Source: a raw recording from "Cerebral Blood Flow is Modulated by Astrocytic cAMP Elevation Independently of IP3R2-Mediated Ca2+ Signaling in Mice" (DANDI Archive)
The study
Astrocytes wrap brain blood vessels. The authors ask whether raising astrocytic cAMP changes vessel diameter, and whether this needs calcium release through the IP3 receptor type 2. They use bPAC, a bacterial enzyme that makes cAMP under blue light, expressed in mouse cortical astrocytes by AAV.

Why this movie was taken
It is one of many recordings and belongs to the control group for the bPAC mice. The mouse is female, 12 weeks old, under ketamine-xylazine; the file metadata names an Itpr2 (IP3R2) mutant strain, so its exact genotype is uncertain. Somatosensory cortex is viewed from above with a one-photon macroscope. Albumin-mScarlet labels plasma, so surface vessels are bright. Left: fluorescence. Right: smoothed change from the first 18 s, -5% (black) to +5% (white); bright lines along both walls mean widening, dark lines narrowing, one of each movement. Blue light is on from 18.9 to 19.9 s; its leak into the camera can dim all vessels then. The clip covers 0 to 119.2 s in 150 frames, each averaging four raw frames, cut from a longer recording. Sideways shifts were corrected and broad brightness changes divided out, but bleaching may still slowly brighten all vessels. Scale not recorded.

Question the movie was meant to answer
Does vessel diameter change after a blue-light pulse in a control mouse, and if so when and where?

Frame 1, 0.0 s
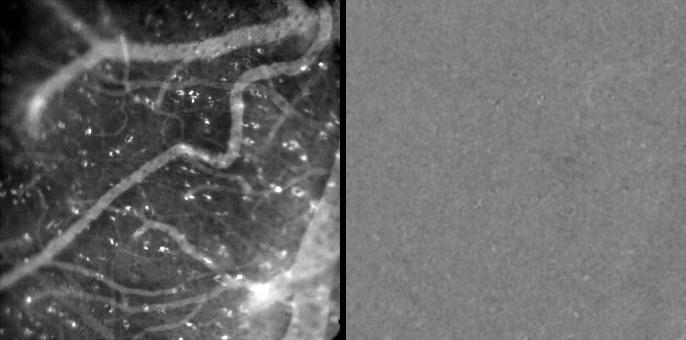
Blood crosses the surface of this cortex through pial vessels filled with albumin-mScarlet, so the signal traces the plasma column and its edges mark the inner wall. The long, winding vessel of nearly even calibre is probably an artery. The broad trunk at the edge, where several thinner branches converge, is probably a large vein, and the wide vessel opposite may be another. Scattered bright spots outside the vessels may be cells that have taken up the tracer or are autofluorescent.

In arteries, ring-shaped smooth muscle sets diameter: calcium-driven myosin activity contracts it, and relaxation widens the lumen. Veins have little muscle and mostly follow pressure and flow. Below the surface, astrocyte endfeet wrap penetrating vessels and can release signals that adjust this tone; pial arteries can follow through conducted signals. In bPAC mice, blue light would raise astrocytic cAMP. This control asks what light alone, or spontaneous vasomotion under ketamine-xylazine, does to diameter without that cAMP rise.

The network is now at rest, before light. The change map is nearly uniform, with no paired lines along any wall, so no vessel differs detectably from its average calibre in the first 18 s. Flow itself cannot be judged from one frame.

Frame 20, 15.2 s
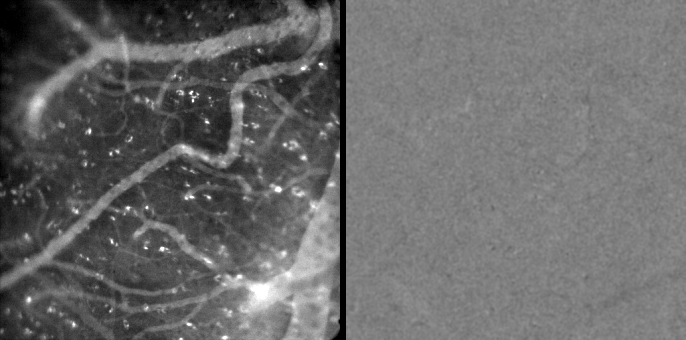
The smooth muscle of the probable artery is already cycling gently before any light. Its lumen swings by a little over 1% either side of its mean, wider near 1.6 and 9.6 s and narrower near 6.4 and 11.2 s, together in the straight segment, the bend and the stretch beyond it. Dark traces along the artery at 5.6-6.4 s mark one narrowing. Such swings are close to the limit of this view, but the large upper vein stays flat over the same time, so this is probably slow vasomotion. In anaesthetised mice, cortical arterioles oscillate by about 3% at roughly 0.15 Hz while venules hardly move (PMC10942987). This moving baseline is what any response to light must exceed.

The bend also flickers across its full lumen: its plasma signal is lower from 6.4 to 8 s, higher near 10.4 s and back to baseline by 15.2 s. The stretch beyond it tends to change in the opposite direction, with an abrupt border between them, which fits a slight tilt or depth change better than an altered mix of red cells and plasma in flowing blood. At 14.4-15.2 s a thin looped vessel beside the large vein briefly carries less plasma signal, perhaps because more red cells pass through it.

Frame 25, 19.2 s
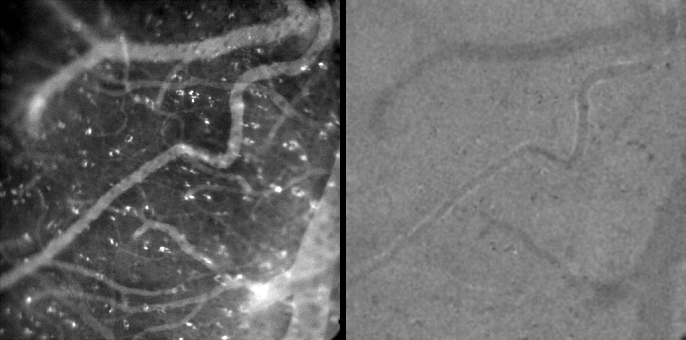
The probable artery is widening again, and the rise begins just before the light, as its smooth muscle relaxes spontaneously. Its lumen is about 1.4% above baseline at 17.6 s and 1.7% at 18.4 s, only as much as the earlier swings, and faint bright lines lie along the bend and long straight segment. At the bend the lumen brightens too, so a slight depth change may contribute. By 19.2 s, during the pulse, bright lines flank much of the artery, uneven in strength, and the widening has reached about 2.6%, beyond any swing seen before the light.

The large, probable veins only darken across their full width, without bright wall lines. That dimming, shared by the artery's centre, fits blue light leaking into the camera, not constriction or loss of plasma. An even leak would not widen the arterial profile or brighten its walls selectively.

Because the rise precedes the light, the pulse cannot have started it; it looks like another turn of the same slow vasomotion. Light could still be enlarging it, which must be judged once the leak ends.

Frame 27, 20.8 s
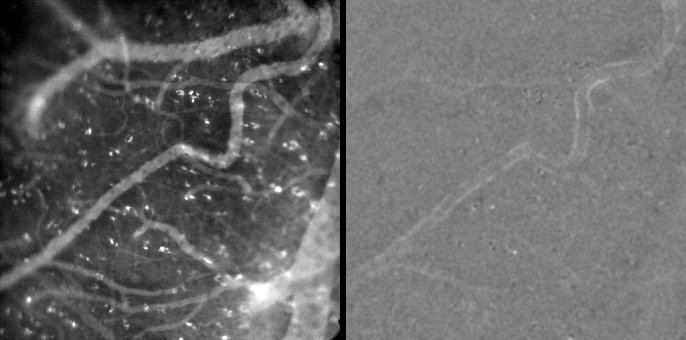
The probable artery is now at the peak of its widening, about 3.6% above baseline at 20.0 s and 3.3% at 20.8 s, so its smooth muscle has relaxed a little along most of its visible length. With the light off and only a trace of vein darkening left, bright lines flank both walls through the bend and the long straight segment, and both walls move outward. This supports a real, small dilation rather than a product of light leak. A side branch near the artery's far end also brightens, as does a thin vessel beside the upper large vein by 20.8 s, though both are too narrow to separate widening from extra plasma signal.

The large, probable veins return to baseline without wall lines, so the change is selective for the artery. The arterial stretches move together within one frame, which could reflect relaxation conducted through coupled endothelium and muscle, or a shared signal. In other work, blue light alone relaxes arteriolar muscle under ketamine-xylazine and spares veins, but dilates arterioles by 14% or more at its usual power (PMC5290324). Here the early onset favours vasomotion. This peak is more than twice the swings before the light, however, so light may have added to it.

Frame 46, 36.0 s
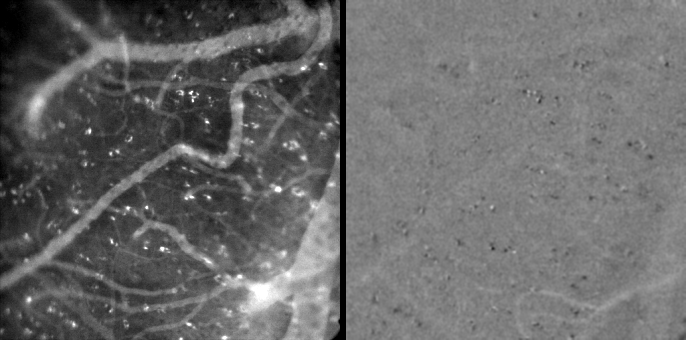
The artery regains its tone and goes back to its gentle cycling. Its widening falls to about 1.4% at 21.6 s and is near baseline at 22.4-24.0 s. It then dips about 1% below baseline at 24.8 s, when dark traces lie along the stretch beyond the bend. That dip is no deeper than the narrowings before the light, so it is the next trough of vasomotion rather than a special undershoot. Smaller swings follow, with another trough near 31.2 s. The large dilation lasted roughly 5-6 s and began before the pulse, which fits one strong vasomotion cycle better than a sustained response to light, though a light contribution cannot be excluded. At 24.0-24.8 s the bend brightens across its whole lumen while the adjoining stretch darkens, again suggesting tilt or depth change.

Near the large vein, the thin looped vessel carries more plasma signal, faintly by 25.6 s and most strongly at 35.2-36.0 s. The loop peaks first and the path leading to and across the vein peaks a frame later, so plasma-rich blood is probably moving toward the vein. The path continues over the vein's outline and does not neatly follow the visible tributaries, so it may be an overlying, perhaps dural, vessel. Dark and bright specks at the scattered spots suggest slight tissue or focus drift.

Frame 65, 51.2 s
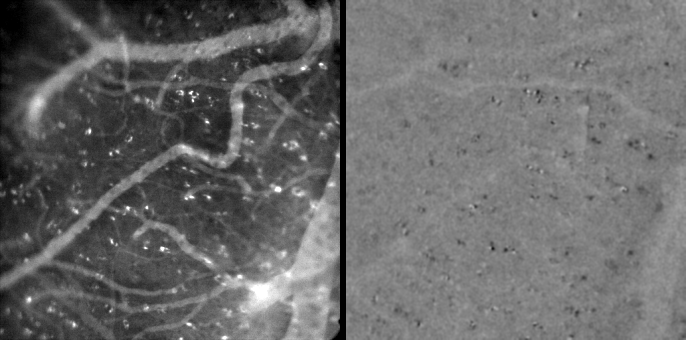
The artery's muscle keeps cycling around its resting tone, with no sustained late response to the light. It relaxes weakly at 40.8-42.4 s, widening by about 1.6%, when faint brightening runs along much of its length. It then narrows by about 1.4% at 44.8 s and widens again by nearly 2% at 49.6 s. These swings resemble those before the pulse, and the large upper vein does not share them, so they are probably vasomotion. The bend also brightens across its lumen, most clearly at 41.6-43.2 s and again near 49.6-50.4 s, where tilt or depth change probably adds to the signal.

The looped path near the large vein has nearly faded by 38.4 s and returns faintly near 42 s. A thin vessel crossing the artery also gains plasma signal, waxing and waning, and is clear at 48.8 and 51.2 s. It follows its visible course past the artery, but also continues beyond it across a branch of the large vein, so an overlying, low-flow vessel receiving more plasma-rich blood is a plausible guess. The large vein brightens slowly across its width without wall lines, which more likely reflects signal drift than dilation.

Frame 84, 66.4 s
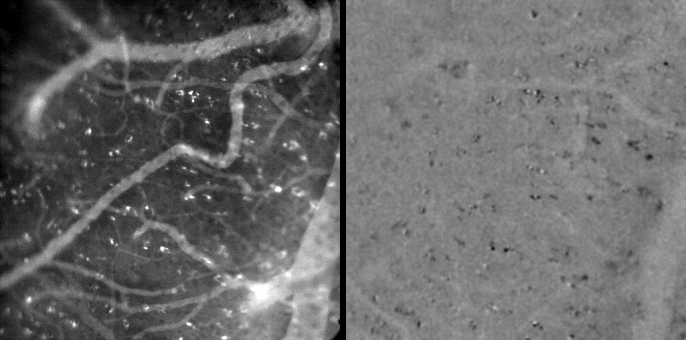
The artery shows no sustained change in calibre, only more low-amplitude vasomotion. It is about 1.2% wider at 57.6 s and about 1.4% narrower at 64.0 s, within the swings seen before the light. Its bend brightens across the lumen around 53.6 s and again from 56.8 to 59.2 s, and weakens by 61.6 s. At 64.0 s part of the bend carries a bright line on one wall and a dark line on the other, which means slight sideways movement, and by 66.4 s little remains. The bend's signal still stops abruptly at its end, so local motion or depth change explains it better than a red-cell change, which flowing blood should carry onward.

The looped vessel beside the large vein now shows blood moving. Its two arms brighten together at 57.6-58.4 s; by 59.2 s they have faded while the path leading to and across the vein is at its brightest, and by 60.0 s it has nearly gone. A short, plasma-rich stretch of blood probably passed from the loop toward the vein in about a second. It repeats the order seen in the same vessel earlier, and marks a fixed channel whose red-cell content varies. The large vein stays diffusely brighter without paired wall lines, so venous widening is not established.

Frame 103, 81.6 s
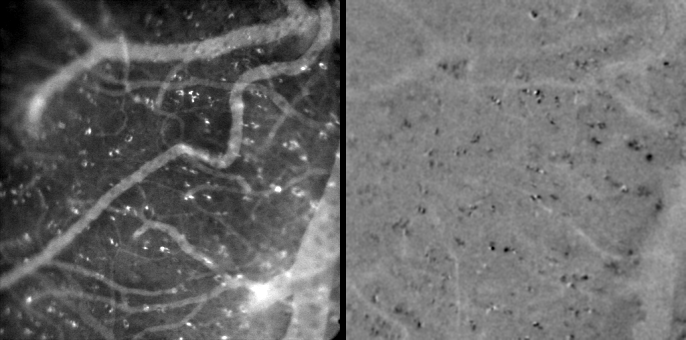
The artery keeps cycling, with no sustained dilation. Its lumen is about 1.3% wider at 68.0-68.8 s and 1.9% wider at 75.2 s, then about 1.5% narrower at 79.2 s, when faint dark lines run along the bend. These are the same size as the swings before the light, so vasomotion continues at its resting strength. The bend also brightens across its whole lumen from 68.0 to 71.2 s and weakens by 73.6 s, more than the change in width would explain, so tilt or depth change contributes.

The thin vessel crossing the artery carries a raised plasma signal through most of this interval, on a slow climb with faster fluctuations. It is strong at 71.2 s, dips near 73.6 s, is strong again at 76.8 and 79.2 s and only partly weaker at 81.6 s. Fewer red cells or slight widening could each raise it, and the vessel is too narrow to separate them; slow signal drift may add to the climb. Its path still continues past its visible course across a branch of the large vein, so an overlying vessel remains possible. Fine vessels near the large vein and lower in the cortex brighten at other times, so the faster changes look local rather than network-wide.

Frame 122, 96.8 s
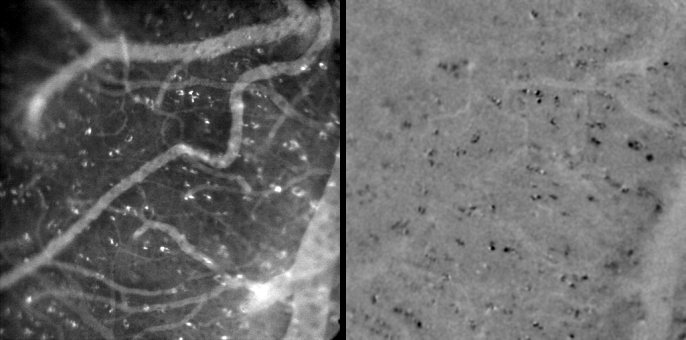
The artery relaxes in a stronger vasomotion cycle, widening by about 2.5% at 87.2-88.8 s, then narrowing to about 1% below baseline at 92.0 s. Brightening runs along the bend, the long straight segment and a side branch near its far end, strongest around 88-89 s and nearly gone by 91.2-92.0 s. The lumen gains signal as well as the walls, unlike the change around the light pulse, so the map shows no clean pair of lines. The profile itself is wider in both the straight segment and the stretch beyond the bend, while the large upper vein does not share the swing. No light came before this cycle, so spontaneous relaxation can approach the size seen around the pulse. A smaller widening of about 1.7% follows at 93.6 s. At 94.4 s the bend's two walls change in opposite directions, which is slight movement.

The thin crossing vessel keeps its raised plasma signal, strong from 89.6 to 94.4 s and a little weaker at 96.8 s. It does not fall with the artery at 92.0 s, suggesting that its plasma content or calibre varies partly independently. Neither change indicates a sustained late response to light.

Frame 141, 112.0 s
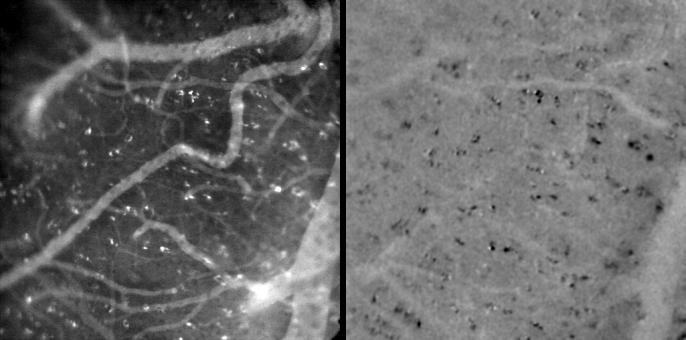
The artery relaxes again, and this time as strongly as it did around the light pulse. Its lumen widens from about 1.4% at 97.6 s to 3.1% at 99.2 s and 3.6% at 100.0 s, then is back at baseline by 102.4 s. The change spans the bend, the long straight segment and the stretch beyond the bend, and a side branch brightens too. Bright edges show in places, partly hidden because the lumen has also brightened. No light came at this time, so vasomotion alone can produce a dilation of this size and length, which weakens the case that the pulse enlarged the earlier one. A trough of about 1.7% follows at 108.0 s, then a small rise of about 1.5% at 111.2 s. Near 104 s mainly one wall of the bend stays bright, which points to slight movement.

The thin crossing vessel fluctuates differently. It keeps much of its signal while the artery is widest, weakens on the far side of the artery at 100.8-103.2 s, then recovers and is strongest there at 112.0 s. This argues against one shared focus change and supports locally varying plasma content or calibre, which this vessel is too narrow to separate.

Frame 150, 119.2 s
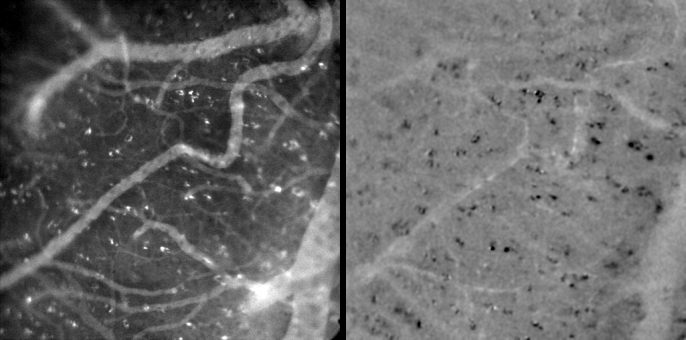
The probable artery may be starting another relaxation as the clip ends. Its calibre stays near baseline until 118.4 s, when only the bend brightens across its lumen. At 119.2 s the lumen is about 2.5% wider, and the rise spreads along the long straight segment, the artery beyond the bend and fine branches, including a thin curved vessel meeting the bend's near end. Spread over so much of the arterial tree suggests shared vasomotion. However, the signal lies more on one wall of the bend and of the stretch beyond it, so slight movement contributes, and one frame cannot establish a full cycle.

The thin crossing vessel keeps its raised plasma signal throughout, dipping a little near 115.2 s, so it still varies partly independently of the artery.

Over the whole clip, the artery's muscle relaxed and contracted repeatedly, usually by 1-2%. The two largest widenings, each about 3.6%, peaked at 20.0 s, around the light, and at 100.0 s, without any light. The first began before the pulse, and no sustained dilation or constriction follows. Spontaneous vasomotion explains this best, although one pulse cannot exclude a small light effect.

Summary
Arteries on the cortical surface set their calibre through ring-shaped smooth muscle, while veins mostly follow pressure and flow. Albumin-mScarlet fills the plasma, so a widening artery gains signal along both inner walls. The probable artery cycled gently throughout, usually widening and narrowing by 1-2% every several seconds, already before the light. A larger widening began by 17.6 s, reached about 3.6% at 20.0 s with paired wall lines, and was near baseline by 22.4-24.0 s, followed by an ordinary trough of about 1% at 24.8 s. Later widenings reached about 1.6% near 41 s, 1.9% near 50 and 75 s, 2.5% near 88 s and 3.6% at 100.0 s; a last rise was starting at 119.2 s. The large upper vein did not cycle, and the large, probable veins dimmed only during the pulse, as light leak predicts. The bend's whole-lumen flickers probably include tilt or depth change. A thin vessel crossing the artery slowly gained signal, and a looped vessel passed plasma-rich blood toward the large vein.

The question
Partly. The probable artery widened by about 3.6% around the pulse, from about 17.6 to 23 s, through its bend, long straight segment and the stretch beyond. The rise began before light at 18.9 s, so the pulse did not start it, and an equal widening peaked at 100.0 s without light. Spontaneous vasomotion is therefore the likeliest cause. The peak did exceed every swing in the first 18 s, and arteries in three other control recordings also reached a small maximum of about 1% at 19-21 s, within or near their own spontaneous range, so a small added effect of light stays open. No sustained arterial dilation or constriction follows through 119.2 s, and venous diameter change is not established. The percentages come from lumen profiles; without a scale, absolute size remains unknown.

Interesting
Three stretches of the artery widened and narrowed together within one frame, at roughly 0.06-0.15 Hz, while the upper vein stayed still. In anaesthetised mice, arterioles but not venules show similar cycling, of about 3% near 0.15 Hz (PMC10942987). Conduction through endothelium and muscle, or a shared drive, could coordinate it; breathing or heartbeat sampled too slowly could imitate part of it. Confidence is good for coordination and low for mechanism. Faster imaging with recorded pulse and breathing, and repeated no-light trials, would test this and any light contribution.

In the looped vessel beside the large vein, the loop brightened at 58.4 s and the path leading to and across the vein at 59.2 s, as its arms faded. The same order appeared at 35.2 and 36.0 s. Plasma-rich blood probably moved toward the vein in what may be an overlying, perhaps dural, vessel. I am fairly sure of the order, less of the cause. Two-photon line scans counting red cells, with depth, would test it.

About two-thirds of the scattered bright spots dimmed by the end, by a median near 5% over all spots, while the large vein brightened slightly. Fixed fluorophore in cells may bleach while flow renews plasma tracer, but the image also lost some sharpness, so drift contributes. Confidence is low. Varying excitation dose and staining for perivascular macrophages would test this.

